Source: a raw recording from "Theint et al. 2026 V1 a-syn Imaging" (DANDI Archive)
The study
Lewy body dementias involve alpha-synuclein aggregates in cortical neurons and impaired visual perception. Thy1-jRGECO1a mice received either alpha-synuclein pre-formed fibrils, which seed aggregates, or a control solution in primary visual cortex (V1), and were imaged awake through a cranial window over the following months. The collection was made to ask how this pathology affects spontaneous and visually evoked neuronal activity.

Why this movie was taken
It is one of many recordings, not chosen for its content, from an awake head-fixed mouse viewing gratings 2 months after injection; which injection is not stated. Upper layers of V1. The red calcium indicator jRGECO1a brightens in neurons and their processes when they fire; aggregates are not reported. Left: fluorescence, fixed contrast. Right: same field, dF/F against each pixel's 30th percentile in the clip, smoothed, black 0% to white +85%; faint flickering grain is photon noise. By protocol, gratings in one of 8 directions appear for 1 s with 3 s of gray between; onsets and directions are not in the file. Pixels 1.1 µm. Excerpt of 59.6 s, 150 frames 0.4 s apart, each averaging 4 raw frames (10 Hz). Frames are rigidly aligned; motion in depth and bleaching are uncorrected.

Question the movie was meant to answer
Which cells or processes, if any, change in brightness during grating viewing, when, and how are any changes distributed in space and time?

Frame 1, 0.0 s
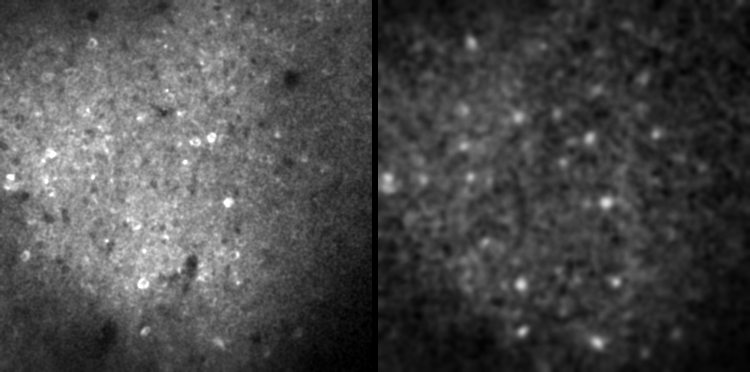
The cells here are neurons in the upper layers of V1, mostly excitatory pyramidal cells given what is known of Thy1 lines. They are embedded in a felt of dendrites and axons. When a neuron fires, calcium enters through voltage-gated channels and binds jRGECO1a, which brightens within tens of milliseconds. In V1 cells of Thy1-jRGECO1a mice half of the signal is lost in about 110 to 180 ms (PMC6181368), so each 0.4 s frame reports recent spiking rather than single spikes. Many somata appear as rings because the indicator carries a nuclear export signal; the few evenly filled ones may be cut off-centre or have indicator in the nucleus. Blood vessels, and probably unlabelled cell bodies, leave dark gaps. In mouse V1, neurons tuned to different directions are intermingled, so each grating should recruit a scattered subset, and the recording tests whether such responses occur.

At this moment the network is already partly active. Roughly twenty scattered soma-sized spots stand above their own baselines, some strongly, while many visible cell bodies do not. The surrounding neuropil is raised by about 20%, most clearly where labelling is bright, suggesting shared synaptic and axonal activity. Whether a grating, spontaneous firing or an arousal change drives this cannot be told from one frame.

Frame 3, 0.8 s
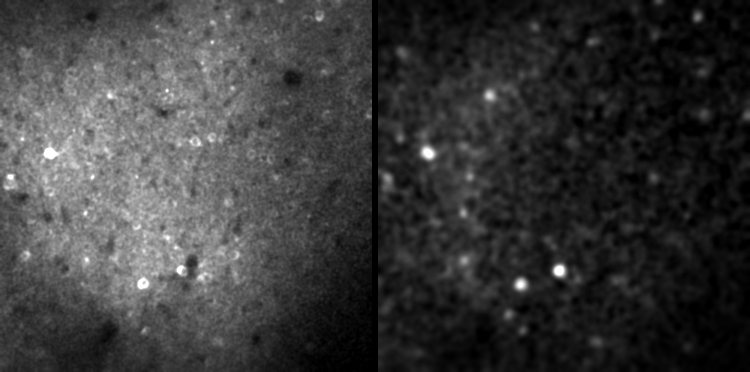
The shared activity peaks and then subsides while a few neurons fire harder, so the population moves from broad activation to sparse, strong activation. The neuropil is still slightly higher at 0.4 s, about 24% above baseline, then falls to about 11% by 0.8 s, staying higher on the better-labelled side. Many active somata fade with it. One bright neuron near the centre has already lost most of its signal by 0.4 s, as expected when spiking stops and calcium is pumped out.

Against this decline, a neuron beside a dark, probably vascular gap and another on the well-labelled side climb over both frames, probably with repeated spikes. The second also shows a short process, likely a dendrite. A neighbour of the first stays active throughout, and another small cell peaks only at 0.4 s.

Vessel gaps and the faint rings of resting cells keep their shape while the signal halves, so falling activity explains the dimming better than tissue movement in depth. This could be the end of a grating response or of a spontaneous event.

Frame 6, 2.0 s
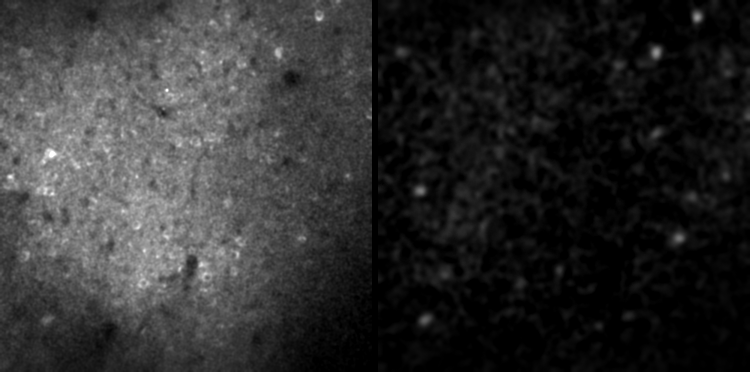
The firing hands over from one small set of neurons to another while the shared activity drains away. The neuropil is near baseline over most of the field by 1.2 s and lingers weakly on the well-labelled side. The neuron there with the short process fades first, from 1.2 s. It still looks bright at 2.0 s despite little dF/F, so its resting signal is high, probably from strong indicator expression. The two cells near the vascular gap hold through 1.2 s, then decay to near baseline by 2.0 s, consistent with spiking tapering off and calcium being cleared.

Meanwhile two neurons on either side of the other large dark gap fire in turn: one flashes briefly at 1.2 s, and the other peaks at 1.6 s and is falling by 2.0 s. A few dimmer, widely scattered cells join at 1.6 to 2.0 s. These staggered onsets suggest separate spontaneous firing or late responses rather than one synchronous volley. Both gaps keep their outlines and the resting rings stay in place, so the newcomers are more likely to be firing than drifting into focus.

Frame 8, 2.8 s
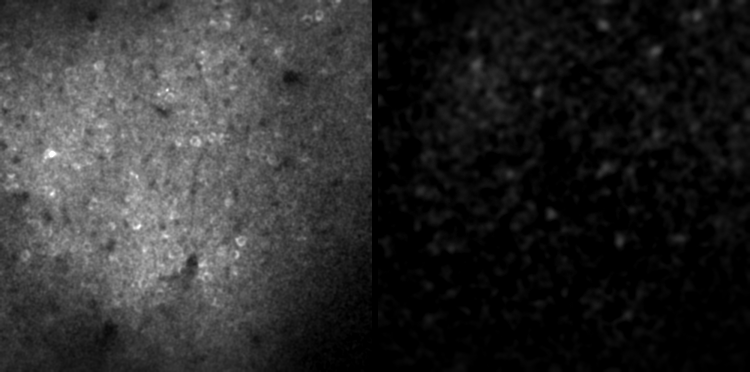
The network settles into a quiet state: the scattered neurons active at 2.0 s stop firing or nearly so, and no comparable group replaces them. Most, including the neuron near the large dark gap, have lost much of their signal by 2.4 s. One on the well-labelled side holds through 2.4 s and drops by 2.8 s. This staggered loss fits separate spike trains ending, followed by calcium clearance, and the neuropil stays within a few percent of baseline across most of the field.

The main newcomer is a weak soma-sized signal with a short extension at 2.4 s, perhaps a neuron and its dendrite. By 2.8 s the extension is barely visible, leaving a faint spot in slightly raised neuropil. Several other faint spots at 2.8 s are near the noise.

Some cell bodies drop from view as their calcium falls, while resting rings and vessel gaps keep their places, so the turnover is one of firing rather than of focal plane. The lull could be a gray period, but timing alone cannot establish that.

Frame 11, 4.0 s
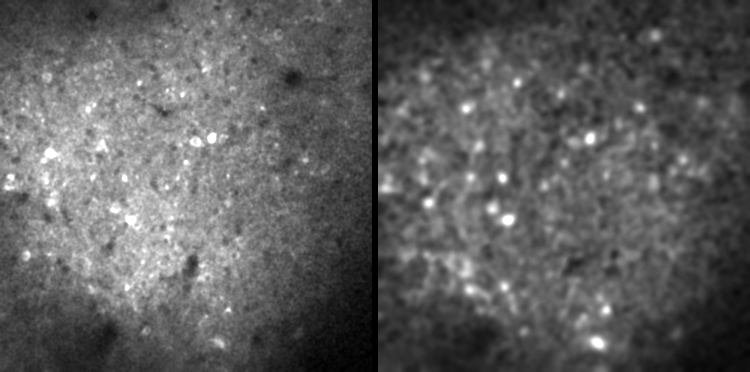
The network leaves its lull and activates broadly, first through a few neurons and then the whole field. At 3.2 s only scattered somata rise, one with a short process, while neuropil is barely raised. By 3.6 s the neuropil brightens across most of the field and one of a central pair of neurons fires strongly. At 4.0 s neuropil is higher still, about 33% above baseline, and about twenty somata are active, including a cluster on the well-labelled side with thin curved processes, probably dendrites. That first central neuron stays high, but most of the 3.2 s cells have faded.

Neuropil and somata rising together suggests shared synaptic drive. The interval since the opening activity is near the 4 s grating cycle, so a visual response is plausible, but one repeat cannot separate it from arousal or spontaneous activity. The vessel gaps keep their outlines, tail included, so recruitment rather than a change of depth explains the new active cells. The absolute gain in fluorescence is several times smaller in the poorly labelled margins than where indicator is dense, which argues against stray screen light.

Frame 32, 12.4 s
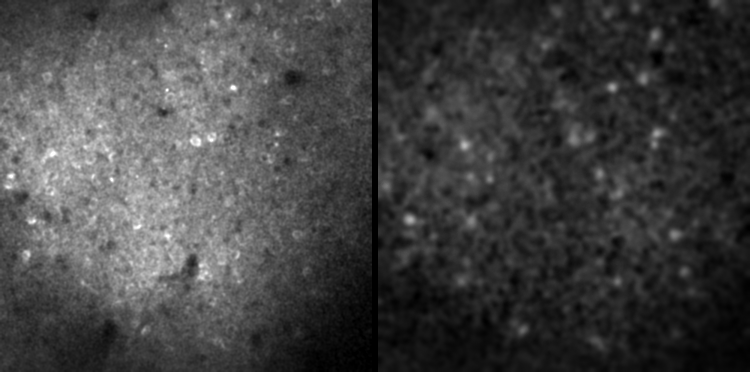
The network passes its strongest activation, repeats it, then settles into sparse firing before a weaker third rise. Neuropil peaks at about 35% above baseline at 4.4 s and is back at baseline by 6.0 s. In that lull a few neurons on the well-labelled side keep firing; one goes beyond the dF/F scale at 6.8 s, probably spontaneously. The second broad activation comes at 7.6 to 8.0 s, with neuropil up about 23% and about eighteen somata active. Both members of the central pair join, and by 8.4 s, as neuropil falls, one of them and a second neuron stand out strongly.

From 9.6 to 11.2 s neuropil stays within a few percent of baseline while scattered neurons fire at different times; one peaks at 10.4 s and dims through 11.2 s as calcium is cleared. Such staggered firing in near-silent neuropil looks spontaneous.

From 11.6 to 12.4 s neuropil rises again, by only about 16%, with about ten somata, and the central pair responds modestly. Activations near 0.4, 4.4, 8 and 12 s are compatible with the grating cycle, though unproven without onset times. Each is weaker than the one at 4.4 s, which could reflect adaptation, different gratings or falling arousal.

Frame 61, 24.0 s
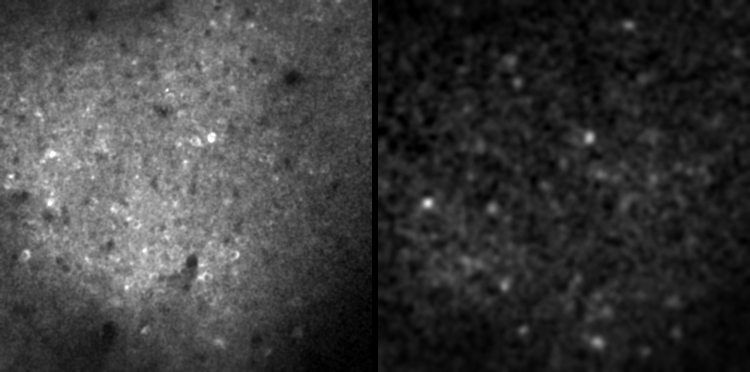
The network runs through three more activations about 4 s apart, with near silence between them, strengthening the case for grating-locked drive. The first, at 16.0 s, is modest: neuropil rises about 12% and few somata join, but one of the central pair fires at the top of the dF/F scale from 15.6 to 16.4 s while its partner responds weakly. By 16.8 s neuropil is at baseline. At 19.6 to 20.0 s neuropil rises about 17%, many somata are active, and two neurons fire strongly, including the partner. By 20.4 s most of this has decayed, and by 20.8 s neuropil sits at or below baseline almost everywhere. Isolated neurons still fire in this lull: one beside the tailed gap brightens at 21.6 s and dims by 22.0 s, probably spontaneously.

At 23.6 s neuropil rises as much as at 20 s, with fewer strong somata, and the first member of the pair leads again. That cell outlasts the neuropil at 24.0 s, when a neuron on the well-labelled side also brightens. The pair's alternation over three activations could reflect different direction preferences, though three cannot establish tuning. Spacing fits the protocol, and the gap keeps its tail throughout, so a large depth shift is unlikely.

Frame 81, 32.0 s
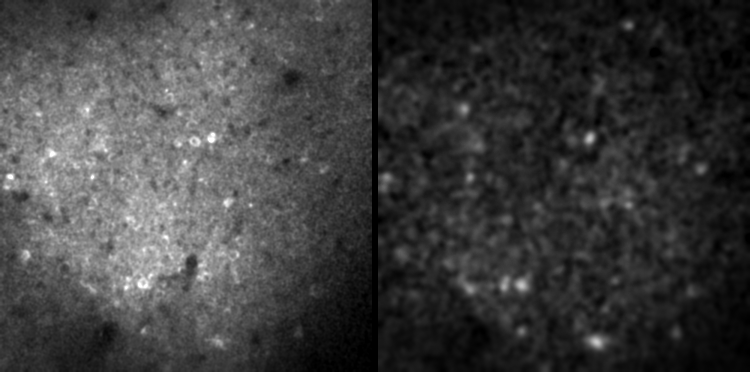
The network has run through another broad activation, a deep lull and a new rise, and some of the same neurons join again. At 28.0 s neuropil is raised about 14% and both members of the central pair are active together, so their alternation is not strict and opposite direction preferences become less likely. The stronger member outlasts the neuropil at 28.4 s, fades, then fires again at 32.0 s. Two neighbouring neurons near the gap's tail also join at both 28.0 and 32.0 s. Repeated recruitment suggests broad tuning, or drive such as arousal.

Between activations a few neurons still fire. One near the centre and one at the dim margin brighten at 25.2 s. At 30.0 s, with neuropil at or below baseline, the strongly expressing neuron on the well-labelled side peaks together with two distant cells, and all are fading by 30.4 s. This looks like a small spontaneous co-activation. At 31.2 and 31.6 s neuropil is diffusely raised with few strong somata; the main group appears only at 32.0 s. Shared synaptic input may be building before many cells spike. The roughly 4 s spacing again fits gratings, but onset times are missing.

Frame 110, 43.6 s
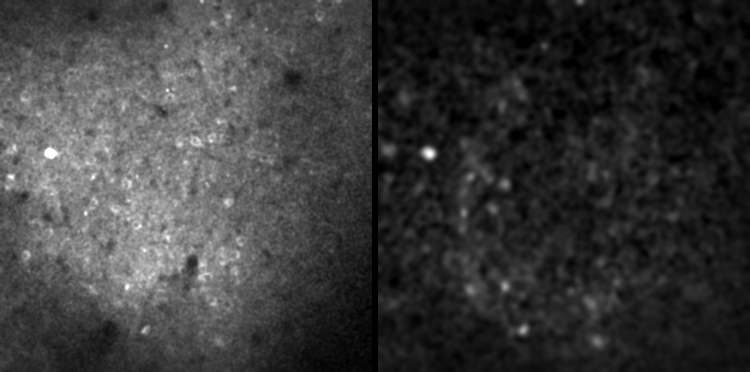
The network goes through three more activations, each with a different leading cell, separated by deep lulls. At 35.6 to 36.4 s neuropil rises about 12% and one of the central pair fires at the top of the dF/F scale. At 38.0 s, while neuropil is at baseline, several widely separated neurons flash together, led by the one beside the tailed gap. The neuron near the other gap and the strongly expressing one join them. All three had fired in quick succession in the first 2 s, so they may share input that is not tied to the shared rhythm.

At 39.6 s neuropil is raised across most of the field. By 40.0 s many somata are active, including the two neighbours near the gap's tail and the other member of the pair. By 40.8 s neuropil is near or below baseline, and only isolated neurons brighten through 42.4 s.

By 43.2 s neuropil has recovered modestly, and the strongly expressing neuron has brightened beyond the dF/F scale, with a thin curved process visible. It stays bright at 43.6 s, probably from a burst of spikes, while the central pair stays quiet. The gain is too local for a field-wide brightness change. The roughly 4 s recurrence with changing members suits gratings of different directions, but this cell's burst may only coincide with the drive.

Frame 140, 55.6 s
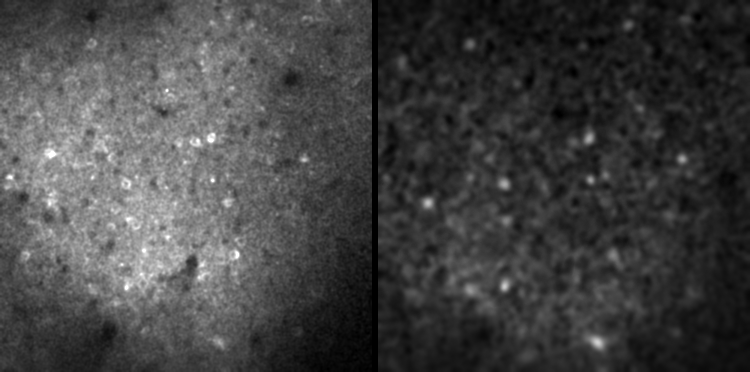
The shared drive weakens, then recovers, with mostly different neurons firing strongly each time. At 45.6 s several scattered neurons fire while neuropil is at baseline, probably spontaneously. The next activation, near 48 s, is the weakest so far: neuropil rises only 6 to 8%, mainly in the part of the field around the tailed gap, and one neuron leads. At 52.0 s neuropil rises about 10%; one of the central pair and a cell beside it respond, as does a stronger cell in the dimmer part of the field. By 54.0 s the network is in a deep lull.

The neuron that led at 43.2 s fires beyond the dF/F scale again at 53.2 s, when most neuropil is low, joined by several weaker cells, and is near baseline by 54.0 s. That burst falls out of step with the shared drive, so its earlier one may also have been spontaneous.

An isolated neuron starts to brighten at 54.4 s and peaks at 54.8 s with a few others, as neuropil begins to rise. By 55.6 s those early cells fade while neuropil reaches about 15% and the pair's other member joins. Changing membership at roughly 4 s spacing suits gratings of different directions, though onsets remain unknown. The gap's tail persists throughout, arguing against a large depth shift.

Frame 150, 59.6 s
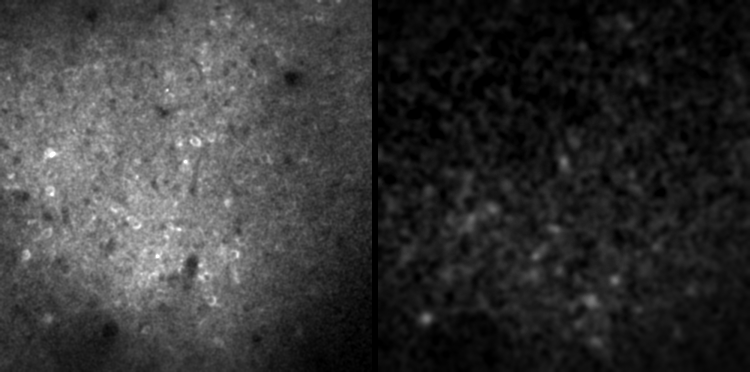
The network falls from the broad activation into its deep lull, where a small group of neurons fires hard together, and ends with neuropil rising again. At 56.0 to 56.4 s shared activity drops while one neuron on the well-labelled side is at its peak. By 56.8 s that cell has largely faded and neuropil is at or below baseline almost everywhere.

In this silence the strongly expressing neuron fires beyond the dF/F scale from 57.6 to 58.4 s, lighting a thin curved process that is probably a dendrite, and is fading by 58.8 s. At 58.0 s at least five other scattered somata fire strongly with it, among them the neuron beside the tailed gap, the one near the other gap, and the cell that peaked at 56.4 s. Neuropil is then only about 4% above baseline. This is a coordinated event in a few neurons about 2 s out of step with the shared drive, so it is probably a spontaneous ensemble; a visual trigger cannot be excluded.

At 59.2 to 59.6 s neuropil recovers by about 8%, unevenly, with only weak somata, as before the 32.0 s burst. The rise again comes about 4 s after the last, fitting gratings without proving them. Uniform dimming at 56.8 s cannot explain such local gains.

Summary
Neurons in upper V1 share synaptic input but spike in small, scattered, changing subsets. jRGECO1a shows both levels, with neuropil reporting pooled activity in dendrites and axons, and somata reporting recent firing. Broad activation was under way at 0 s and recurred on essentially every 4 s cycle, near 4.4, 8, 12, 16, 20, 23.6, 28, 32, 36, 39.6, 43.5, 48, 52 and 55.6 s, with a new rise at 59.6 s. It was strongest at 4.4 s (neuropil up about 35%) and weakest near 48 s (6 to 8%). Between these events neuropil fell to or near baseline, while isolated neurons still fired.

The kymograph follows one member of the central pair. It brightens near most multiples of 4 s, strongly near 4, 8, 16, 28, 32 and 36 s, but weakly near 12, 20 and 52 s and hardly above its surroundings near 40 and 44 s. The cell's gain therefore varies while the rhythm persists. A strongly labelled neuron instead fired mostly out of step, at 0.8, 30.0, 43.2, 53.2 and 57.6 to 58.4 s. Vessel outlines and resting rings keep their form throughout, so depth shifts do not account for these events.

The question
The movie answers this largely. Scattered somata, a few thin processes and the neuropil brighten; shared events last about 1.5 s and recur every 4.0 s across most of the labelled field. A fixed 4 s cycle accounts for about 63% of the variation in field brightness, against at most about 12% for other periods tried. The same cycle accounts for 30 to 35% in two other grating recordings, but only 5%, no more than chance, in a black-screen recording of this mouse three months later. Grating-locked drive is therefore the best explanation. In other V1 work neuropil also follows gratings more reliably than single somata do (PMC5519560). Active neurons are intermingled, with no clear clustering or travelling wave, though some neuropil rises are uneven. Without onsets and directions, response latency, tuning and the stimulus-evoked fraction remain unknown. Firing in lulls, as at 30.0, 38.0, 53.2 and 58.0 s, is probably spontaneous. The movie cannot reveal the injection or any effect of aggregates.

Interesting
1. The central neuron's response does not simply scale with shared drive. It is near the top of the dF/F scale at 16 and 36 s, when neuropil rises only about 12%, yet weak near 40 s, when neuropil rises about 16%. Direction preference could explain this. I am moderately sure of the dissociation but unsure of its cause. Aligning many trials to grating direction and subtracting local neuropil would test it.

2. Several neurons that fire in lulls do so together: the strongly labelled cell, the one beside the tailed gap and one near the other gap fire in quick succession at 0.8 to 1.6 s and together at 38.0 and 58.0 s, about 2 s out of step with the shared rhythm at the last two. They could form a spontaneous ensemble, as described in awake mouse V1 (PMC8376248), or share a movement-related input. Confidence is moderate because the events are few. Longer dark recordings with running and pupil records would test it.

3. The strongly labelled neuron fires intensely and looks evenly filled even at rest, although no nuclear filling was reported in Thy1-jRGECO1a lines (PMC6181368). It could be a distinct cell type, a hyperexcitable or stressed cell, or simply one with more indicator or cut off-centre. I am confident of the bursts, but not of the cause. Repeated imaging, targeted recording, and later staining for cell type and phosphorylated alpha-synuclein, compared with control-injected mice, would test this.

